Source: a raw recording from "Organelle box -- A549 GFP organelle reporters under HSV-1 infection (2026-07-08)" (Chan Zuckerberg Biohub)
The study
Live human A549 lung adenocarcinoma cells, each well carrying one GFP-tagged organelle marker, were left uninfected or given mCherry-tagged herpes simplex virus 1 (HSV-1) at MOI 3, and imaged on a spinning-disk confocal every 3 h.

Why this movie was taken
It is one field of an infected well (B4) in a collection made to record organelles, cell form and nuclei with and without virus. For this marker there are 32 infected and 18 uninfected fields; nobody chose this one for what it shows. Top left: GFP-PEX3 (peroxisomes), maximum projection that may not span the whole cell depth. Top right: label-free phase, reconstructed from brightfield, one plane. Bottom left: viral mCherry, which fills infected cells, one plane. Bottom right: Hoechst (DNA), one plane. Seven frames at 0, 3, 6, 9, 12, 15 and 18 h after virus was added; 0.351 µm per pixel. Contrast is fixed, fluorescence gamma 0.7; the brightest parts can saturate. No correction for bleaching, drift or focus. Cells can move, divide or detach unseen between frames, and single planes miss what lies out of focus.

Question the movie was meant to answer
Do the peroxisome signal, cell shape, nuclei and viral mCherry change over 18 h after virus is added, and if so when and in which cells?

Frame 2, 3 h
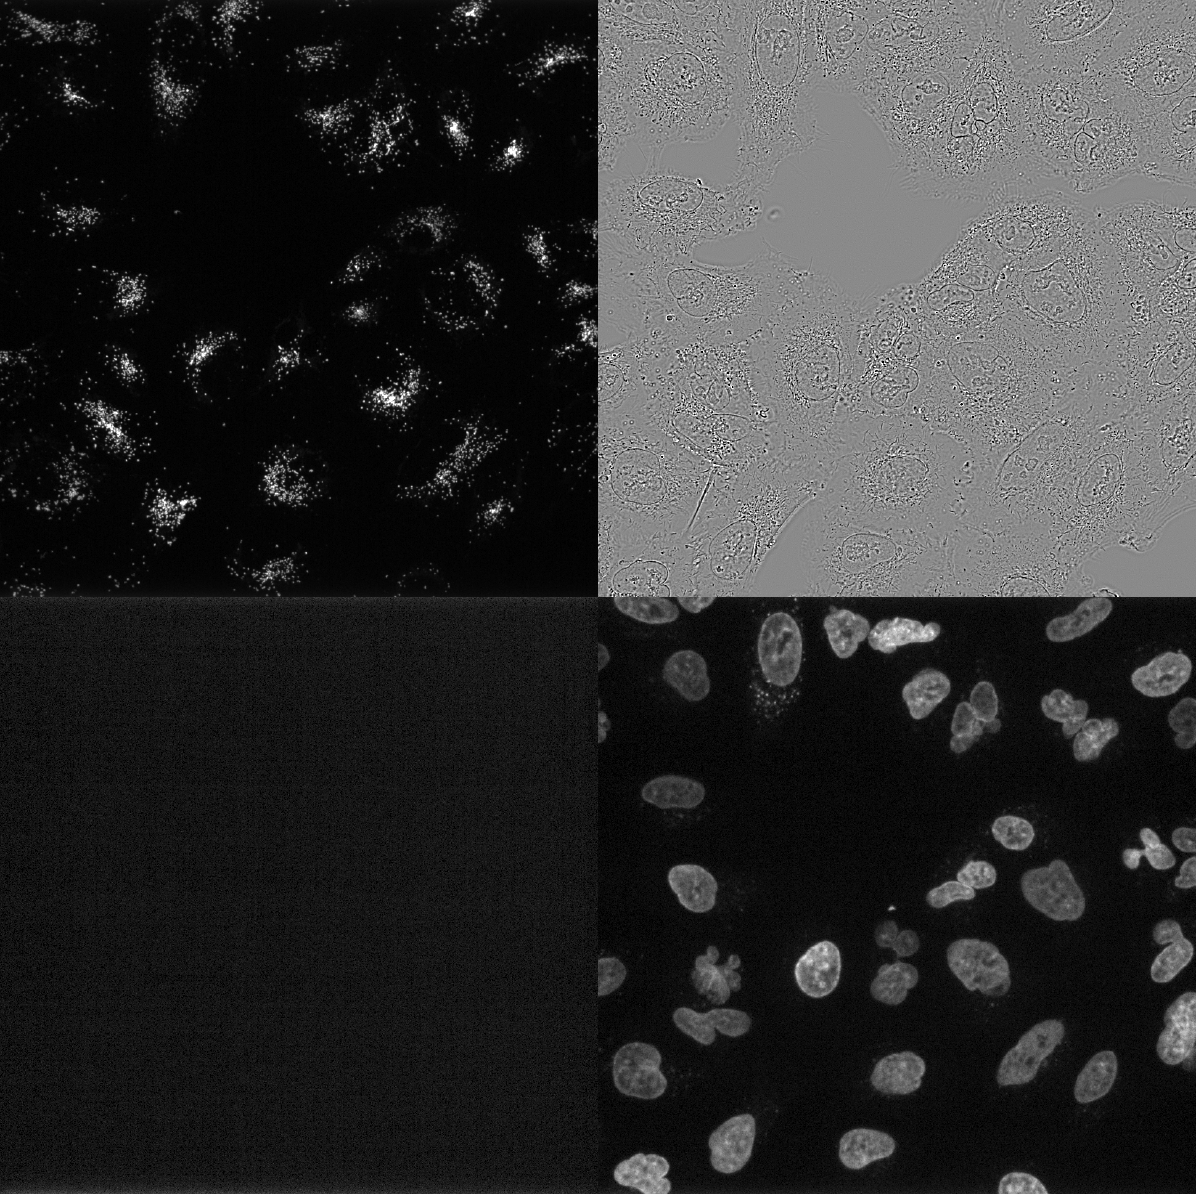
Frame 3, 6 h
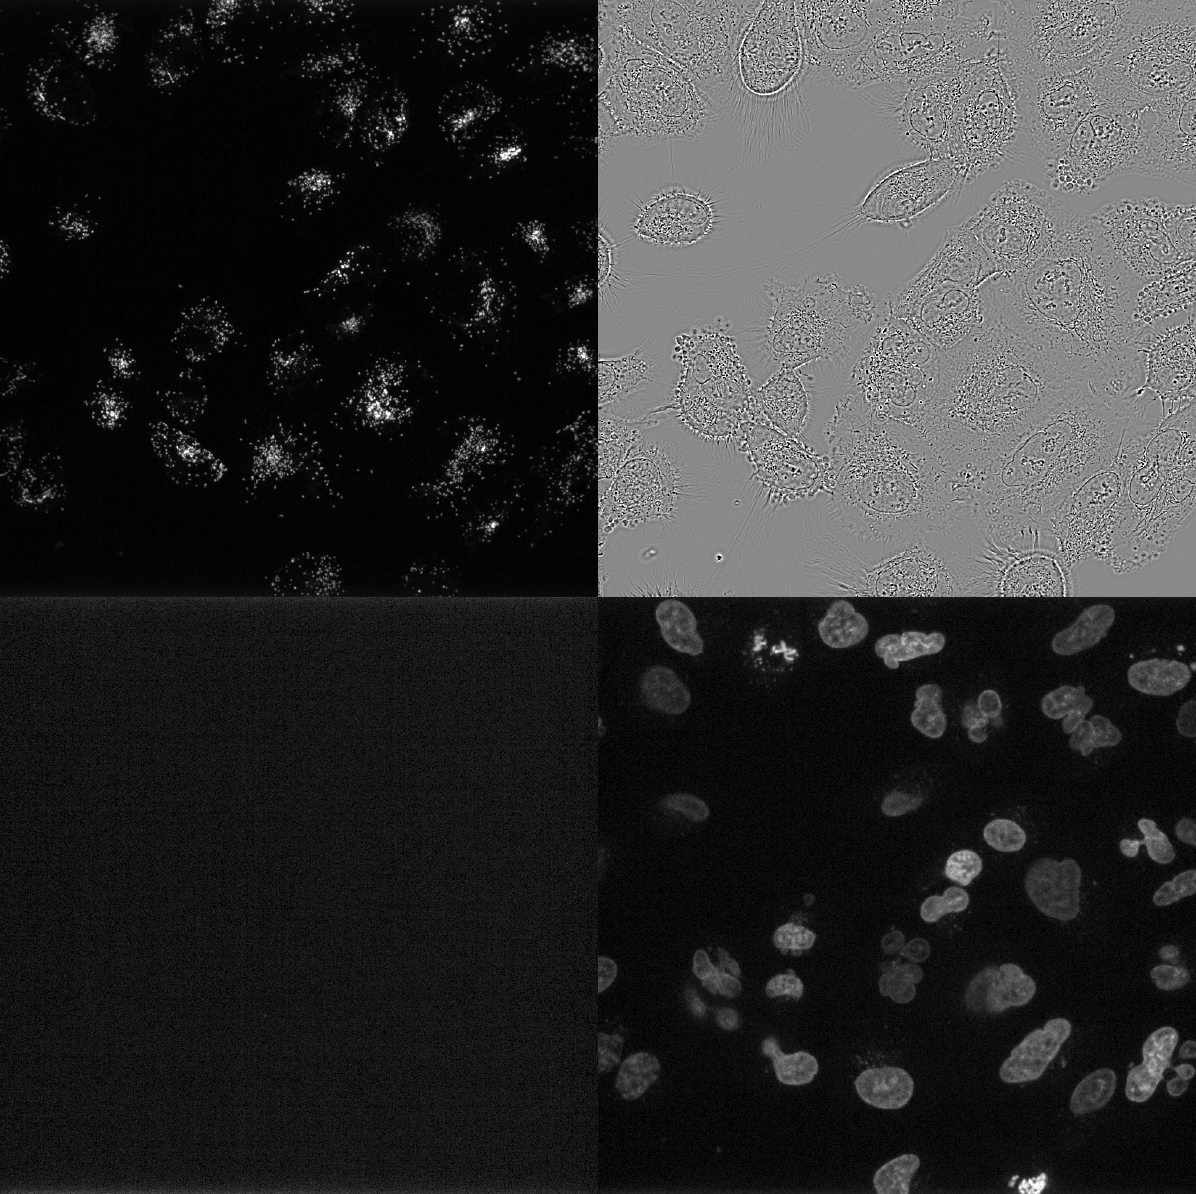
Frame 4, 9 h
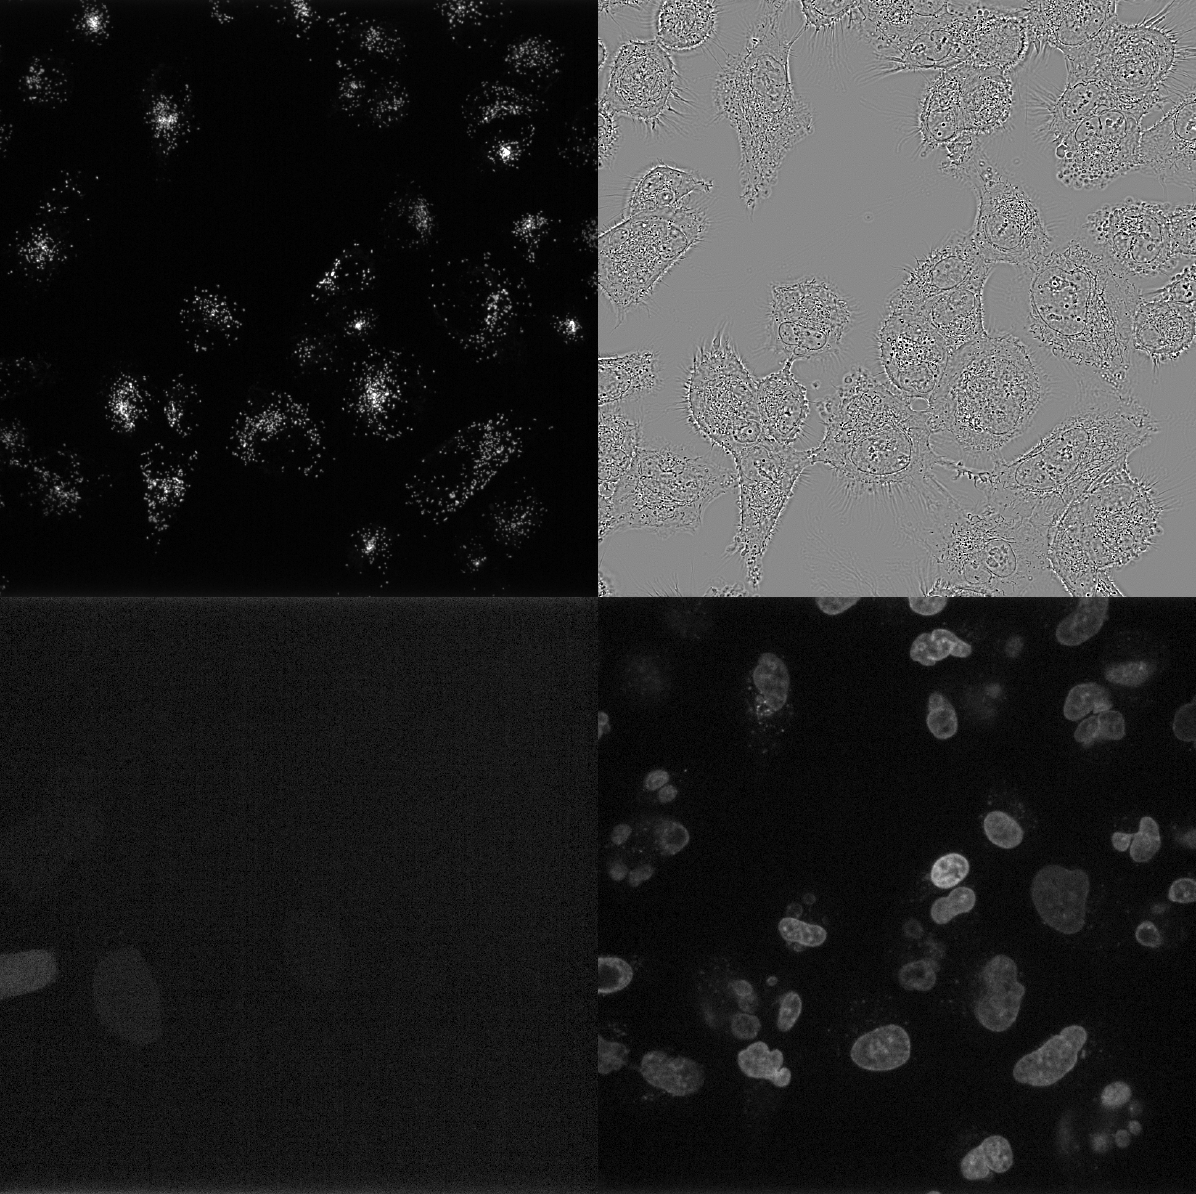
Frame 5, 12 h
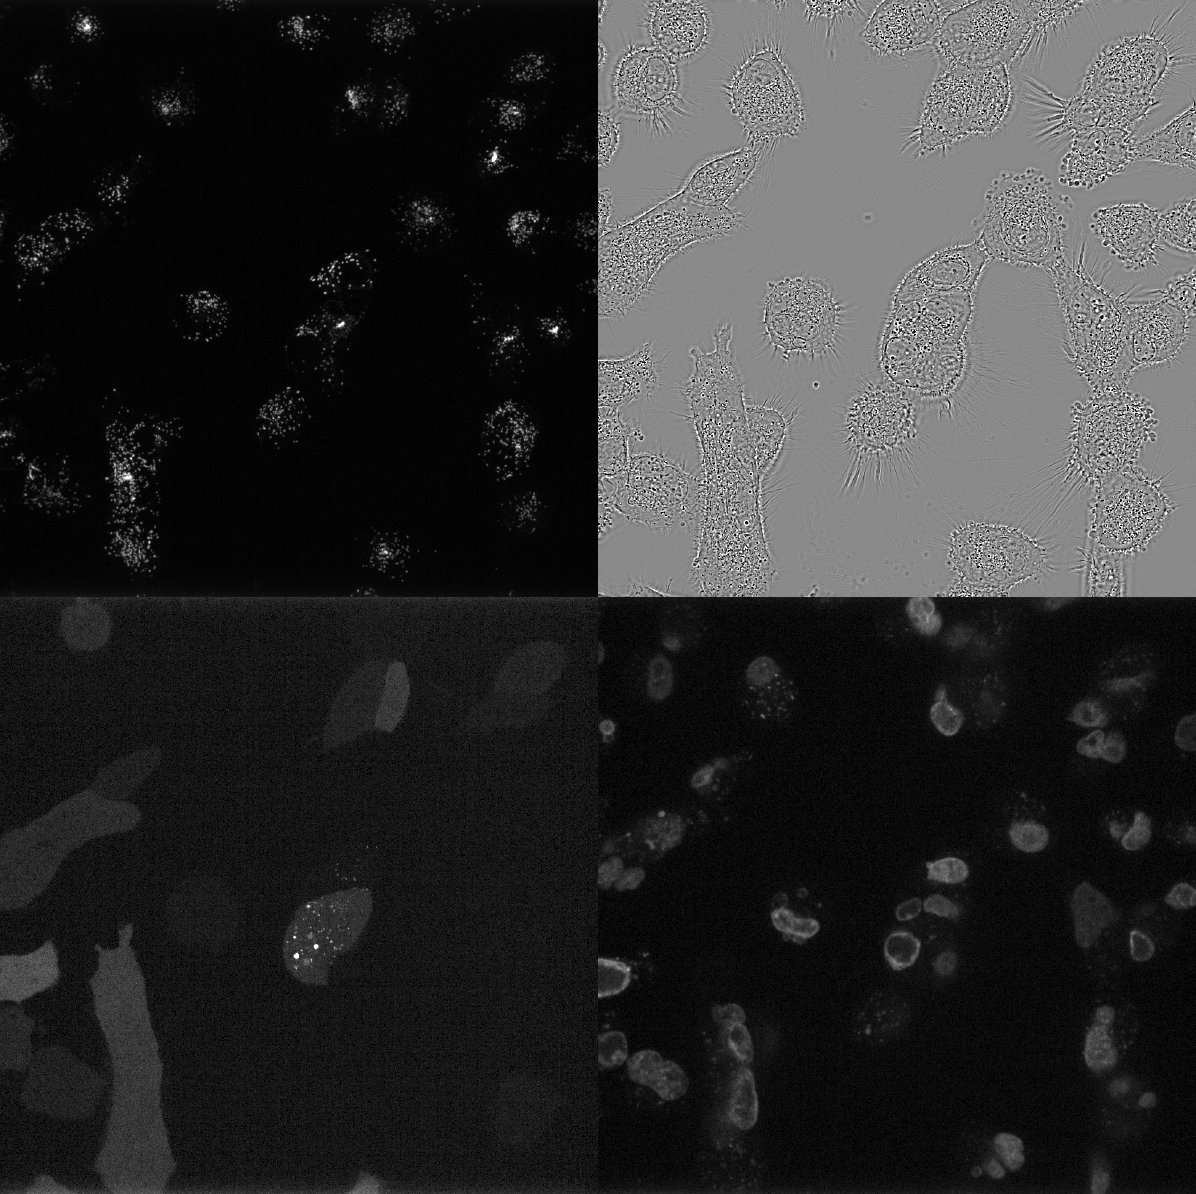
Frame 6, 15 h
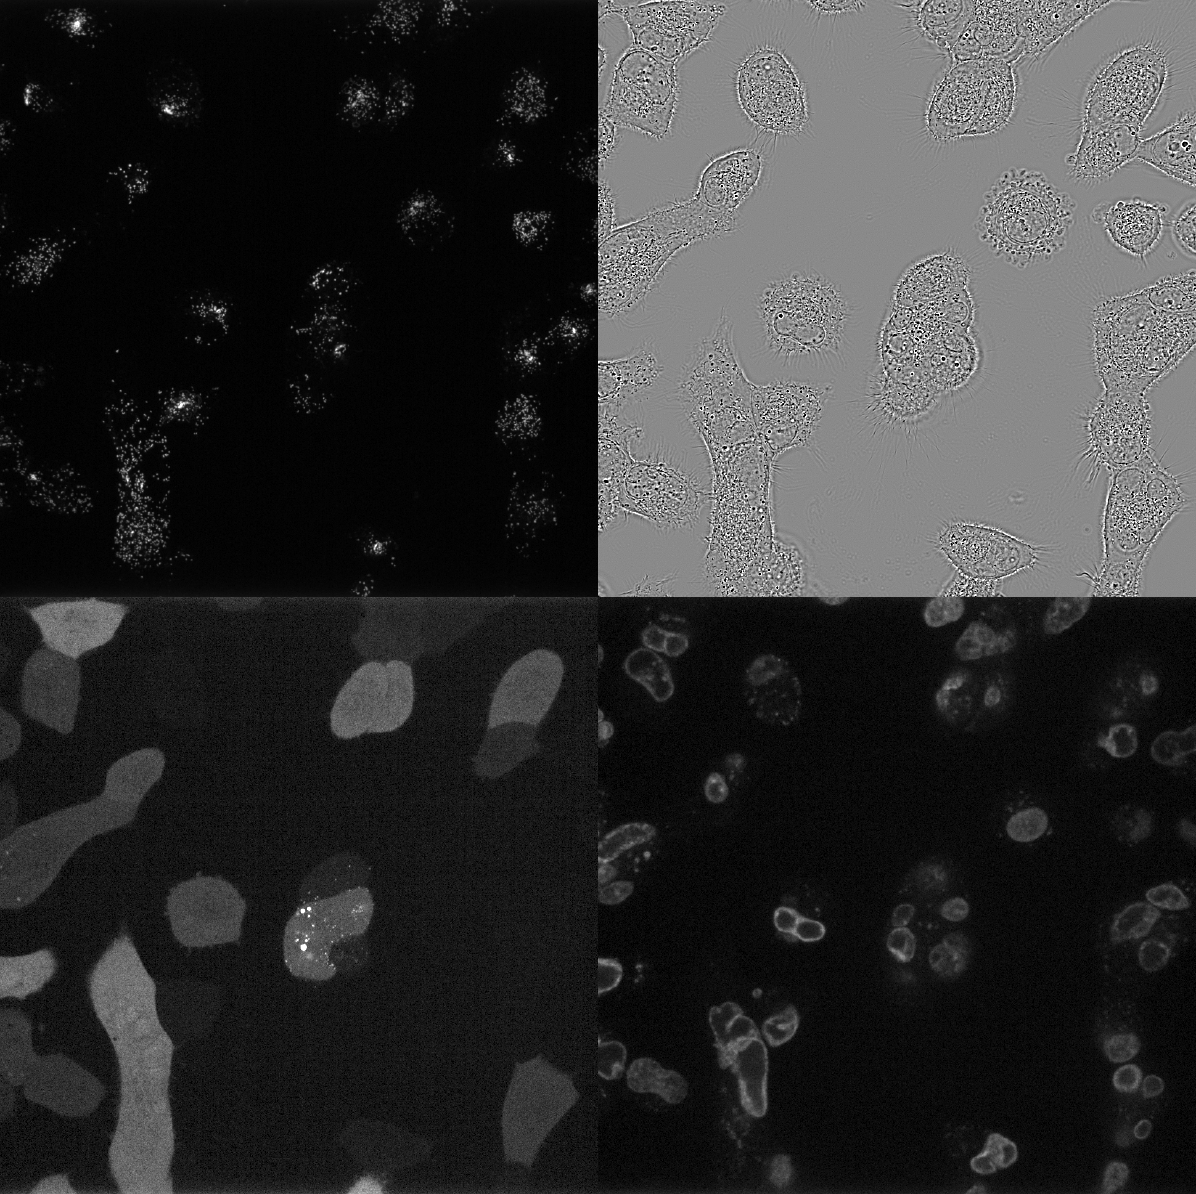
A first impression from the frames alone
Cells retract one sampling interval before any detectable viral reporter. Seen: several cells pull back onto retraction fibres and the sheet opens at 6 h, while mCherry first appears at 9 h, once in a cell of the contracted group. The notes record that uninfected fields stay covered. Established: in fibroblasts, vhs lowers integrin adhesion gene expression within 8 h. Inference: a viral effect on adhesion or contractility may precede detectable reporter. A component of the inoculum, or a signal passing between cells, could also act on cells that are not yet expressing virus.

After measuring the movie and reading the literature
Some cells shrink before the virus marker shows
In one filmed field of lung cells given herpes simplex virus, several cells pulled in their edges at 6 hours, before the virus's red marker could be detected at 9 hours; gaps opened by 9 hours in all four infected fields examined, but in the other three the marker was already visible in a few places at 6 hours.

The tests that would show what causes this could not be run: there is no mock or inactivated inoculum, no mutant, no early viral protein and no adhesion marker, and cells were not all tracked. What can be said is narrow.

In the main field, several cells pull in between 3 and 6 h, leaving fans of retraction fibres and reopening a closing gap. Cover rises to 0.92 at 3 h, then falls to 0.83 at 6 h, 0.78 at 9 h and 0.62 at 15 h. No mCherry is detected at 6 h: 8 of 8 hand-placed ellipses are within the random range, although the same measure sees dim cells at 9 h. At 9 h it occupies three areas, one in the lower-left contracted group.

Cover falls by 9 h in 4 of 4 infected fields, from two wells, and in neither of two uninfected fields, one of which fills its gaps. With a stricter mask that control dips late, but by eye it remains mostly covered.

The field-wide lead does not repeat. In 3 of 3 other infected fields mCherry is already present at 6 h, and cover falls clearly only at 9 h. Two further measurements go against a general lead. At 9 h reporter-positive cells are smaller than negative ones in 4 of 4 fields, though with 1 to 8 positive cells each. Reporter-negative cells shrank between 3 and 9 h only in the two fields of well B4, not in the two of C4. One eye-tracked cell in B4_7 is contracted before its reporter; in C4_15 some positive cells remain spread. The order varies.

The simplest reading is ordinary cytopathic retraction, which in some cells becomes visible before a dim or slow reporter does. Most nuclei lie in positive cells by 18 h, so prior infection of the retracting cells is likely, but inferred. Single-plane mCherry, gamma, black point and 3 h sampling could themselves make the apparent lag; the retraction is not a projection effect.

The nearest work opened reports HSV-1 cytopathic change label-free from 8-10 h in HeLa. Reporter onset is known to vary by more than 3 h between cells. vhs lowers adhesion gene expression in fibroblasts by 8 h, but a VP22-null virus separates spread from cytopathic effect and Us3 alters actin, so no mechanism is favoured. Inoculum, virion and neighbour effects remain open. Ten word searches found no account of this order in A549 cells, which is weak evidence. This is a known effect with a variable lead, useful mainly as a caution that absence of this mCherry does not show that a cell is uninfected.

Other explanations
(1) Incoming virion components (tegument, vhs) or surface contact without new viral expression: about 8%. For: retraction without reporter. Against: delay to 6-9 h and smaller size of reporter-positive cells; needs inactivated or mutant virus.
(2) Non-viral inoculum or well/medium difference: about 10%. For: controls are other wells and the record mentions no mock inoculum. Against: seen in two infected wells, and positive cells are smaller.
(3) Signal or pulling from infected neighbours: about 6%. For: two cells at upper right in the main field are retracted and reporter-negative at 18 h. Against: they may be late, dim or abortively infected.
(4) Light or dye toxicity, focus or mask effect: about 6%. For: Hoechst falls faster in infected fields (110.8 to 50.6 main, 107.8 to 77.4 D4_3) and mask cover depends on texture. Against: similarly imaged uninfected cells stay spread, and retraction fibres are seen by eye.
The vhs-integrin idea is one candidate among several and untested here.

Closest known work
NEAREST: PMC6249643 (passages opened): label-free live imaging of HSV-1-GFP (CMV promoter) in HeLa, MOI 10; cytopathic effect from 8-10 h. Same: label-free shape change at a similar time. Differs: HeLa, higher MOI, no per-cell order against reporter onset in the passages read. What is left as new is small: in one A549 field, retraction was seen one 3 h frame before this mCherry.
PMC10317221 (passages opened): CPE defined as rounding and broken cell contacts; VP22-null virus gives reporter and progeny without CPE in fibroblasts. Opposite dissociation, later times.
PMC7925104 (passages opened): vhs-dependent fall in integrin adhesome and matrix transcription, protein loss for many genes by 8 h, primary fibroblasts; no retraction in the passages read.
PMC5671993 (passages opened): immediate-early CMV-mCherry HSV-1, MOI 5, Vero; onset varies by more than 3 h, mostly 100-300 min.
PMC10374626 (passages opened): a later subpopulation of infected HeLa cells is smaller and rounder; raised p-ERK in uninfected neighbours; fixed cells.
PMC13431605 (passages opened): Us3-dependent F-actin change, N2A.
PMC6570482 (passages opened): single-cell heterogeneity and abortive infection; nothing on retraction in the passages read.

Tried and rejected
Hidden 6 h reporter: difference maps and row-stripe removal gave nothing above noise in the main field, while the same difference maps found 6 h reporter in 3 of 3 other infected fields. Full cell tracking from 3 to 6 h was not attempted because gap-edge cells moved too far to match safely. Voronoi areas are crude: lobed nuclei merge, counts change, and positive cells are smaller than negative at 9 h but larger in some later frames. Phase texture rises at 6 h in main (8.49 to 10.42) more than in D4_3 (9.11 to 9.41), but focus and thickness are confounded and C4_15 rises little (9.54 to 10.08). The mask of a check at 3.5 treats thin lamellae as gaps, so a lower threshold was used.
DATA HANDLING. Phase and mCherry are single planes, so projection cannot make the retraction; but one mCherry plane, size reduction, gamma 0.7, black point and 8-bit depth could hide dim or out-of-plane reporter and so create an apparent lag. Three-hour sampling can exaggerate or conceal it. No averaging across fields was used, but one field chosen by the first reader is the only one showing the full field-wide lag.

